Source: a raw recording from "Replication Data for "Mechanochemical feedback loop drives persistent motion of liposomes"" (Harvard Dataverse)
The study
The authors combine two purified E. coli proteins with ATP and cell-sized liposomes on a negatively charged supported lipid bilayer, and film them by confocal fluorescence (Zeiss LSM800). There are no cells. MinD is an ATPase that binds membranes with ATP; MinE stimulates its ATP hydrolysis and release. Paper defaults are 2.5 µM MinD, 5 µM MinE-His and 2.5 mM Mg-ATP; whether all apply here is not stated.

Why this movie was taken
It is one of many recordings varying buffer salts, lipid phase separation and the position of MinE's tag. Here liposomes are phase-separated (DOPC/DOPG/DSPC/cholesterol), with MinE-His and 0 mM MgCl2, 100 mM KCl. Panels, left to right: MinE (green), lipid (red), merge; identities are inferred. The lipid dye labels the disordered phase, so ordered domains are dark. MinD is present but not shown. View from above; whether a single plane or a projection is unknown. 158 frames, 100 s apart, printed clock 00:00:00 to 04:21:40; about 0.05 µm per pixel after 4x enlargement, scale bar 5 µm. When protein was added is unknown. It is probably a crop of a larger field. Gamma 0.85 applied.

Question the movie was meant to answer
How are MinE and the lipid label distributed on the bilayer and liposomes over time, and do liposomes change in position, shape or domain arrangement?

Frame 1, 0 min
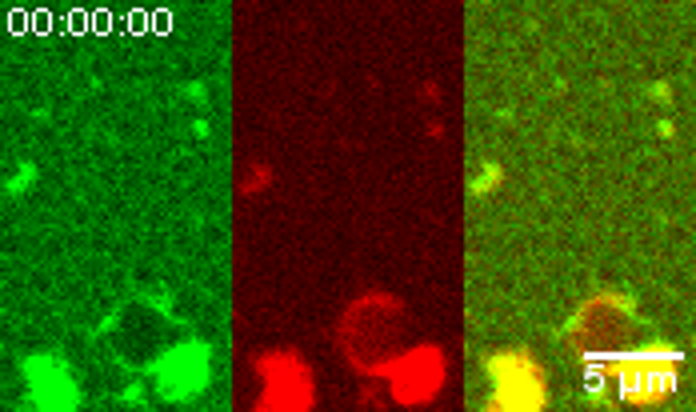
MinD and MinE form a reaction-diffusion system, here rebuilt without cells. From other work, ATP-bound MinD dimerises and inserts its amphipathic helices into anionic membrane; MinE docks on it, triggers ATP hydrolysis and releases MinD, which exchanges its nucleotide and rebinds. Repeated attachment and release can produce travelling or standing protein patterns. Here both the supported bilayer and the liposomes can offer binding sites, so the experiment asks whether this cycle moves or reshapes liposomes, or rearranges their ordered and disordered lipid domains.

At the start of the recording, MinE shows no clear wave on the bilayer; its signal is nearly even apart from a faint, fine mottling that one noisy frame cannot prove to be a Min pattern. One vesicle, roughly 3–4 µm across, carries MinE in uneven patches along its rim, while its lumen is darker than the surroundings, suggesting that MinE is largely kept outside. Its disordered-phase label is also uneven around the rim, but domains cannot be assigned confidently. The vesicle touches a dense lipid body, probably an aggregate or multilamellar liposome, and another lies nearby. Both are also intense in the MinE channel, but saturation and possible bleed-through prevent comparing amounts. Smaller lipid particles, perhaps tiny liposomes or fragments, carry MinE signal too.

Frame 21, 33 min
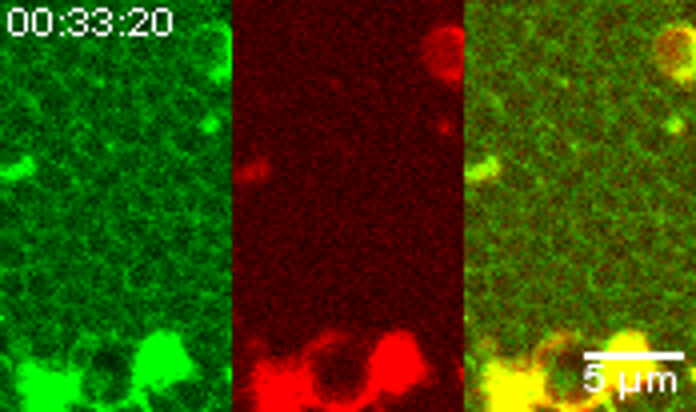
The Min proteins on the supported bilayer make a fine mesh of thin, MinE-rich lines around MinE-poor patches, and it grows clearer rather than appearing suddenly: the faint mottling of the first frames already recurs from frame to frame, and its contrast rises slowly to 33 min while the signal across the bilayer falls by about a tenth. Spacing stays near 1.5 µm, so any coarsening so far is slight. In other work, MinE-His with enough MinD forms stationary, labyrinth-like patterns (PMC8155659), probably because local attachment and release balance while material exchanges through the bulk. The lipid label shows no clear matching mesh, which argues against gross lipid redistribution.

The vesicle moves gradually toward the neighbouring dense lipid body and ends up wedged between the two bodies. Its patchy MinE rim weakens by 28–33 min, and its lipid face darkens inside an uneven rim; this could reflect an ordered domain turning into view, membrane rearrangement or a focus change. A second MinE-decorated vesicle enters from about 18–20 min. Liposomes are therefore mobile, but drift or crowding could explain this as well as Min-driven transport.

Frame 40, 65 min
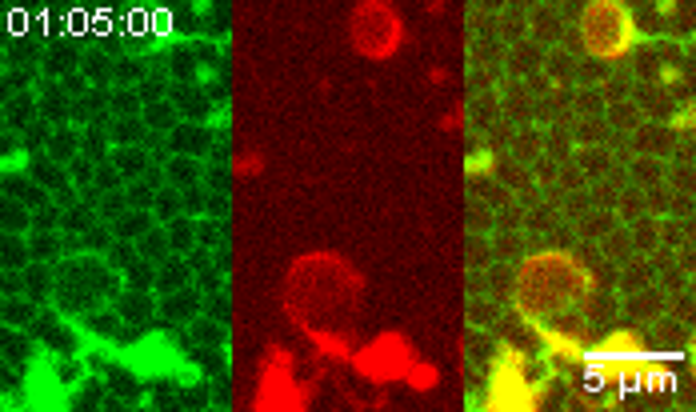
The Min network on the supported bilayer sharpens and then begins to rearrange. Until about 60 min it largely keeps its place, while compartments widen only a little, to about 1.6–1.8 µm, consistent with balanced attachment and release, though 100 s sampling could miss fast turnover. From about 62 min the walls start to shift and MinE between them fades, so the steady phase is ending; a section nearer the bilayer, with less bulk MinE in it, could add to the fading but cannot move walls. The lipid label still shows no clear counterpart.

The wedged vesicle works free, slowly at first and then faster after about 43 min, moving roughly 4 µm. Its label-poor face shifts to a shrinking notch near the dense lipid as labelled membrane comes into view. The vesicle is probably rolling, carrying an ordered domain out of view, although remixing or refocusing remains possible. A MinE-rich lipid strand still joins its base to the dense body, which stretches and gains a small round lobe.

The second vesicle travels a similar distance with MinE concentrated mainly on its trailing side and a thin MinE-rich, tether-like line behind it. Such asymmetry could drive motion, but might instead mark adhesion or pulling; the two vesicles' different directions weaken simple stage drift.

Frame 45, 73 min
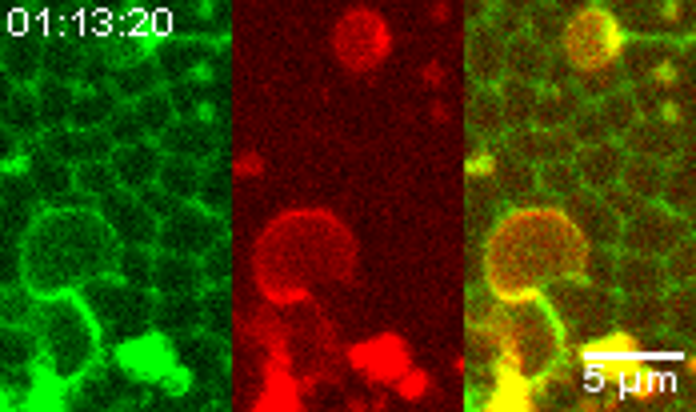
The Min network reorganises abruptly on the bilayer as the vesicle breaks its link to one dense lipid body. Between about 62 and 72 min walls shift and merge, compartments grow from about 1.7 to 2–2.3 µm, and MinE between the walls drops by about a third compared with 60 min. The pattern is then steady again, so this looks like a fast step of coarsening as Min proteins redistribute. The lipid background rises slightly at the same time, so a section nearer the bilayer may add contrast.

The vesicle's MinE-rich strand forks and thins by 68 min; by 70 min it has left that body and become an arc running from the vesicle's base to the other one. The vesicle moves about 2 µm, at roughly 0.4 µm per minute until 68 min and then about threefold slower, fitting release of a tether under tension. Its outline widens from about 4 to 5 µm, perhaps by flattening onto the bilayer or because a different section lies in focus.

The label-poor sector reopens as a clear gap beside the arc, which favours a persistent ordered domain over remixing. The arc carries much MinE but little label, and faint lipid appears inside it by 73 min, so it may edge another liposome. The second vesicle shifts under 1 µm, its MinE still concentrated at the tether.

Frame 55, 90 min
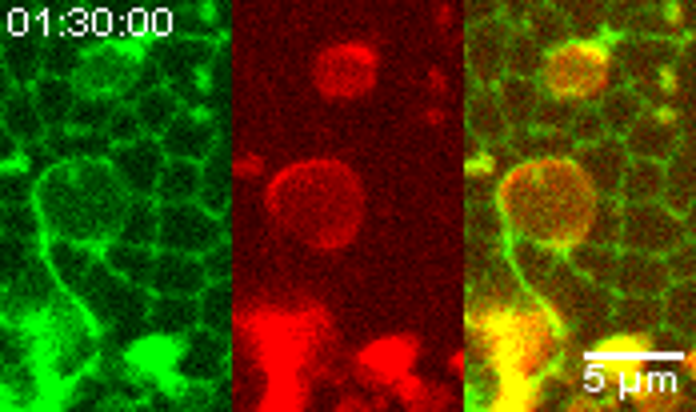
The large vesicle pulls away from the remaining dense body while turning, and its MinE-rich tether lengthens behind it. It advances steadily by about 2.5 µm while the mesh junctions and a nearby lipid particle hardly move, which rules out stage drift as the main cause. The bright label patch beside the tether travels clockwise from base to flank, mostly after 82 min, and the label-poor gap follows it round. This supports rolling with a persistent ordered domain. By 90 min the MinE line runs along the flank and off toward the dense body, so rotation may be winding the tether onto the vesicle; what supplies the force remains unclear.

Diffuse lipid spreads above the dense body from about 85 min and becomes intense by 90 min, probably membrane spreading or entering focus. The second vesicle shifts nearly 2 µm, with MinE and label still enriched near its tether junction.

Compartments now largely persist in place with sharper edges, so coarsening has slowed.

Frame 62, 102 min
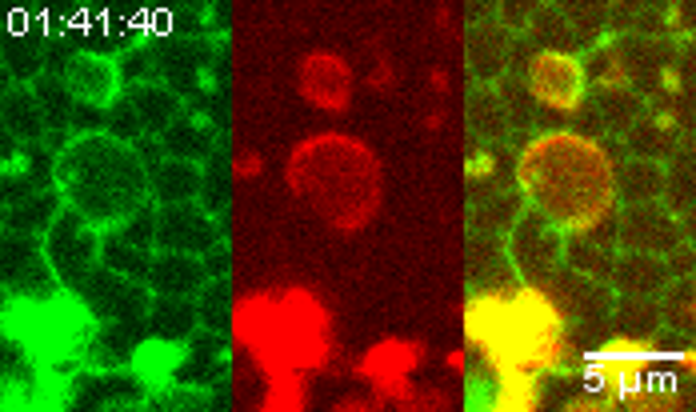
The large vesicle keeps moving away from the dense lipid body, by about 1.5 µm, but now translates with little rotation: its label-poor gap stays on the flank nearest the tether. The MinE-rich tether peels off that flank, and its contact shifts toward the vesicle's base by 97 min. It ends bowed and thinner, so the earlier idea of winding does not hold here. The bow argues against a taut rope, though adhesion to the bilayer could pin it. A second MinE-rich stalk lengthens where the vesicle's base meets the mesh, suggesting another adhesion point.

By 92 min MinE fills most of the expanded dense body, probably because fresh membrane is binding MinD and MinE or entering focus; bleed-through could contribute.

The second vesicle flattens, then shortens and turns upright from 98 min. MinE spreads from its tether junction along the trailing side as it moves roughly 1 µm away. A faint lipid patch appears where it had been, perhaps shed membrane or another liposome. The mesh largely holds in place.

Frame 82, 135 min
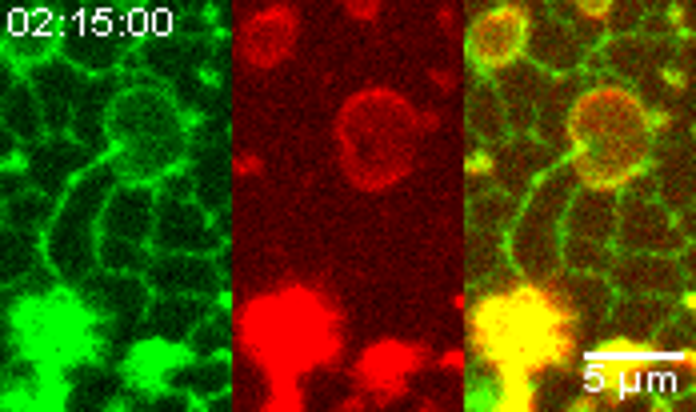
The large vesicle keeps migrating, by about 3 µm, and extends the Min network behind it. Its MinE-rich line thickens at the contact and lengthens as the vesicle advances fairly steadily. A bend marking the contact near 113–118 min then stays in place while new line forms beyond it. This suggests the line is laid down on, or pinned to, the supported bilayer. Faint disordered-phase label follows it when successive frames are combined, somewhat more than along neighbouring mesh walls, so a thin membrane tube drawn from the vesicle and stuck to the bilayer is plausible. The second stalk similarly elongates from the base, and compartments behind the vesicle widen to about 2.5 µm, so coarsening has not quite stopped.

MinE concentrates at this junction and, later, along the trailing base. The label-poor gap reopens as a notch beside the junction by 135 min, perhaps linking an ordered domain to the contact. The vesicle also narrows slightly beside a small lipid particle, which may obstruct it.

The second vesicle moves about 3.5 µm, sideways in the opposite sense, leaving its trailing MinE band as mesh. Shared drift cannot explain this; Min-driven adhesion changes are plausible but unproven.

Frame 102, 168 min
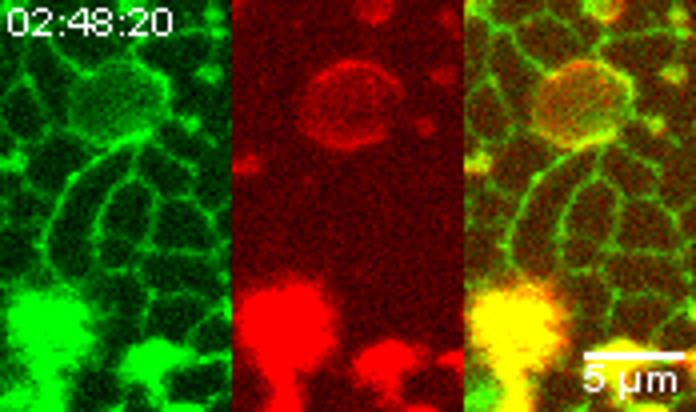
The large vesicle advances in two stages and leaves the Min network ordered behind it. It travels about 1–1.5 µm farther from the dense bodies by 147 min and nearly pauses. After about 157 min it shifts roughly 1 µm sideways, away from the small lipid particle, while widening from about 4 to 5 µm and shortening. Release from that obstacle, changing adhesion or a different optical section could explain the new shape.

MinE gathers into a broad band under the vesicle's base by 147 min, where the long line, the former stalk and a side branch meet. The line's older bend stays put, so it is held by the bilayer along its length. It carries faint lipid label at about twice the share expected from a neighbouring MinE-rich arc, which favours a thin membrane tube adhering to the bilayer over a purely protein line.

The label-poor notch gives way to a gap around the base and then the opposite lower flank, suggesting counterclockwise rolling of an ordered domain. MinE becomes enriched along that flank from 152 min, but whether on the vesicle or adjoining mesh is unclear. The second vesicle slides out of the field between about 142 and 162 min, and mesh occupies its former site.

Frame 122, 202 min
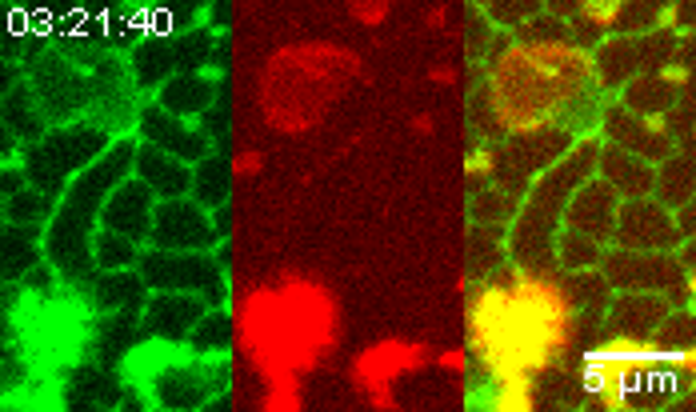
The large vesicle mostly stalls, then lurches away from the MinE junction at its base. Until about 197 min it rounds slightly and shifts only about 0.6 µm; then its labelled part moves about 1.7 µm within some 3 min while the mesh and lipid particles stay put. Such stick-then-slip motion fits partial release of an adhesion, though whether Min activity weakened it is unknown.

The label-poor face persists on the junction side and, after the lurch, becomes a sharply bounded sector filled with diffuse MinE, well above the level inside mesh compartments. This is probably an ordered domain still contacting the bilayer. The MinE may lie on the bilayer beneath it: in a side view of a comparable liposome from this study, MinE coats the labelled rim but is nearly absent from the label-poor rim. The labelled part loses its bright rim and fills in, suggesting flattening or a section nearer its cap, and a compact MinE spot emerges within its face at 198–202 min.

MinE's broad basal band contracts to a branched junction, while mesh closes a compartment beside the vesicle. Faint lipid label follows the straighter upper part of the long line, more than bleed-through along other mesh walls would predict, supporting a membrane tube.

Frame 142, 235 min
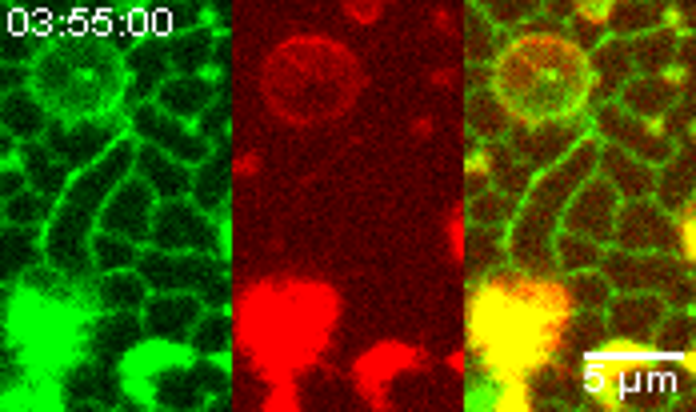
The large vesicle stays near the MinE junction but turns in place, moving its label-poor face from its side to beneath or above it. That face still meets the junction at 207 min. Labelled membrane closes over this side by 213–218 min, and the gap shifts across the base to the opposite lower flank by 230 min. At 235 min the labelled rim is nearly complete around a dark, off-centre patch. An ordered domain rotating out of profile fits this better than remixing, and the vesicle rounds to nearly 5 µm while shifting only about 0.6 µm.

MinE now encircles the vesicle and is stronger across the label-poor patch than across the labelled face by 232–235 min. Since label-poor membrane lacks MinE in a side view of a comparable liposome, the patch probably faces down and this MinE fills the contact with the bilayer, although MinE on ordered membrane is not excluded. Because the mesh also sharpens at 235 min, refocusing may exaggerate the new rim. A central MinE spot stays within about 0.2 µm as the domain turns, so it probably sits on the bilayer underneath.

The surrounding network stays in place, so Min turnover appears to sustain a nearly fixed pattern, while another lipid body appears abruptly at the far side at 203 min.

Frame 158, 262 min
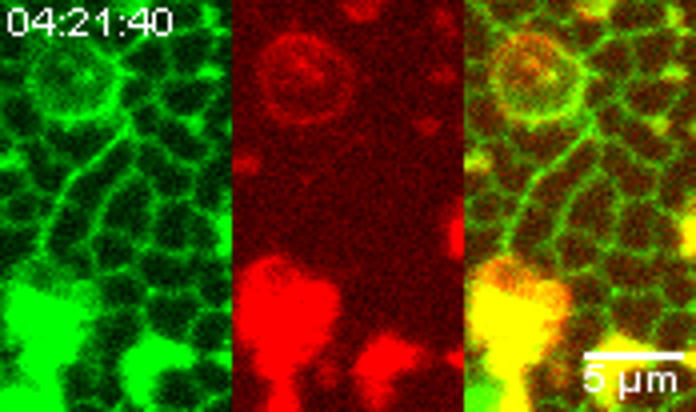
The large vesicle remains held beside the MinE junction, shifting only about 0.3 µm, so its earlier stick-and-slip travel has not resumed by the end of the recording. From about 242 min a strip of disordered-phase label within its face becomes much clearer, persists and reaches the central MinE spot. It probably marks a membrane fold, an inner vesicle or a domain edge entering the section. The spot still hardly moves, suggesting a pinned contact, though it may belong to this strip rather than only to the bilayer below. MinE stays strongest on the rim facing the junction.

The network's main lines hold, but MinE brightens along them from about 240 min while compartments stay dark, and from about 245 min faint new walls begin to divide some larger compartments, including the elongated one beside the long line. Continuing attachment and release can therefore still add boundaries, so the pattern is not simply coarsening or frozen; refocusing could brighten walls but not create new ones.

The larger dense lipid body grows a rounded, less densely labelled lobe from about 252 min, with weaker MinE, while its neighbour's arc compacts into a wedge. Membrane rearrangement or focus change could explain both.

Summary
MinD binds anionic membrane with ATP, and MinE docks on it and triggers its release; repeating this cycle can pattern membranes and may alter adhesion. Here a faint MinE mesh, spaced about 1.5 µm, is already present on the supported bilayer in the first minutes and slowly gains contrast. It reorganises abruptly at about 62–72 min, when compartments grow to 2–2.3 µm, widens further to roughly 2.5–3 µm by about 135 min, and then largely holds its place until walls brighten and new ones appear from about 245 min.

The large vesicle frees itself from dense lipid bodies (about 43–73 min), then migrates in stages, ending roughly 13 µm from its start. It stalls, lurches about 1.7 µm at 197–200 min, then turns almost in place beside a MinE junction. Its label-poor sector, probably an ordered domain, changes position as the vesicle seems to roll. A long MinE line with faint lipid label marks its path. A second vesicle, MinE-rich near its trailing contact, travels and leaves by about 160 min. Min activity probably influences contacts, but MinD and the forces are unseen.

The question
The movie answers this partly. Distribution is clear: MinE goes from a barely visible (0 min) to a high-contrast bilayer mesh (73–262 min) and also decorates liposome rims and contacts, while the lipid label stays on liposomes and dense bodies, with only weak signal along the long line and no clear matching mesh. Position changes are clear: the large vesicle's displacement between 0, 73, 102 and 202 min far exceeds that of nearby lipid particles. Its outline also changes, but flattening cannot be separated from focus. The label-poor sector moves (73, 102, 202 min) and is replaced by a near-complete rim at 262 min, suggesting domain reorientation rather than proven remixing. Without a no-ATP or no-MinE control, Min-driven causation remains open.

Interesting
First, the vesicle leaves a lasting MinE line along its path, bordering an elongated compartment at 202 and 262 min. The line carries more lipid label relative to MinE than a neighbouring mesh arc, so it is probably a thin membrane tube stuck to the bilayer. In a comparable recording from this study, at a different salt level, trailing MinE lines also carry MinD and lipid, and in other work Min cycles stretch membrane tubes and promote adhesion and spreading (PMC7986748). I am confident of the line and fairly confident of the tube. Dyes for both lipid phases, z-stacks and ATP removal would help.

Second, the label-poor sector coincides with diffuse MinE and faces the junction at 202 min. A side view of a comparable liposome shows MinE on labelled but hardly on label-poor rim, so the signal more likely comes from the contact with the bilayer than from ordered membrane binding MinE. Confidence is low to moderate. An ordered-phase dye, labelled MinD, z-stacks and single-phase vesicles would test this.

Third, the vesicle sticks, slips and rolls beside a MinE junction. Local Min turnover may strengthen and release adhesion unevenly. Stick-slip is fairly clear, its cause is not. Faster three-dimensional imaging with ATP-hydrolysis-deficient MinD, plus FRAP at the junction, could test it.

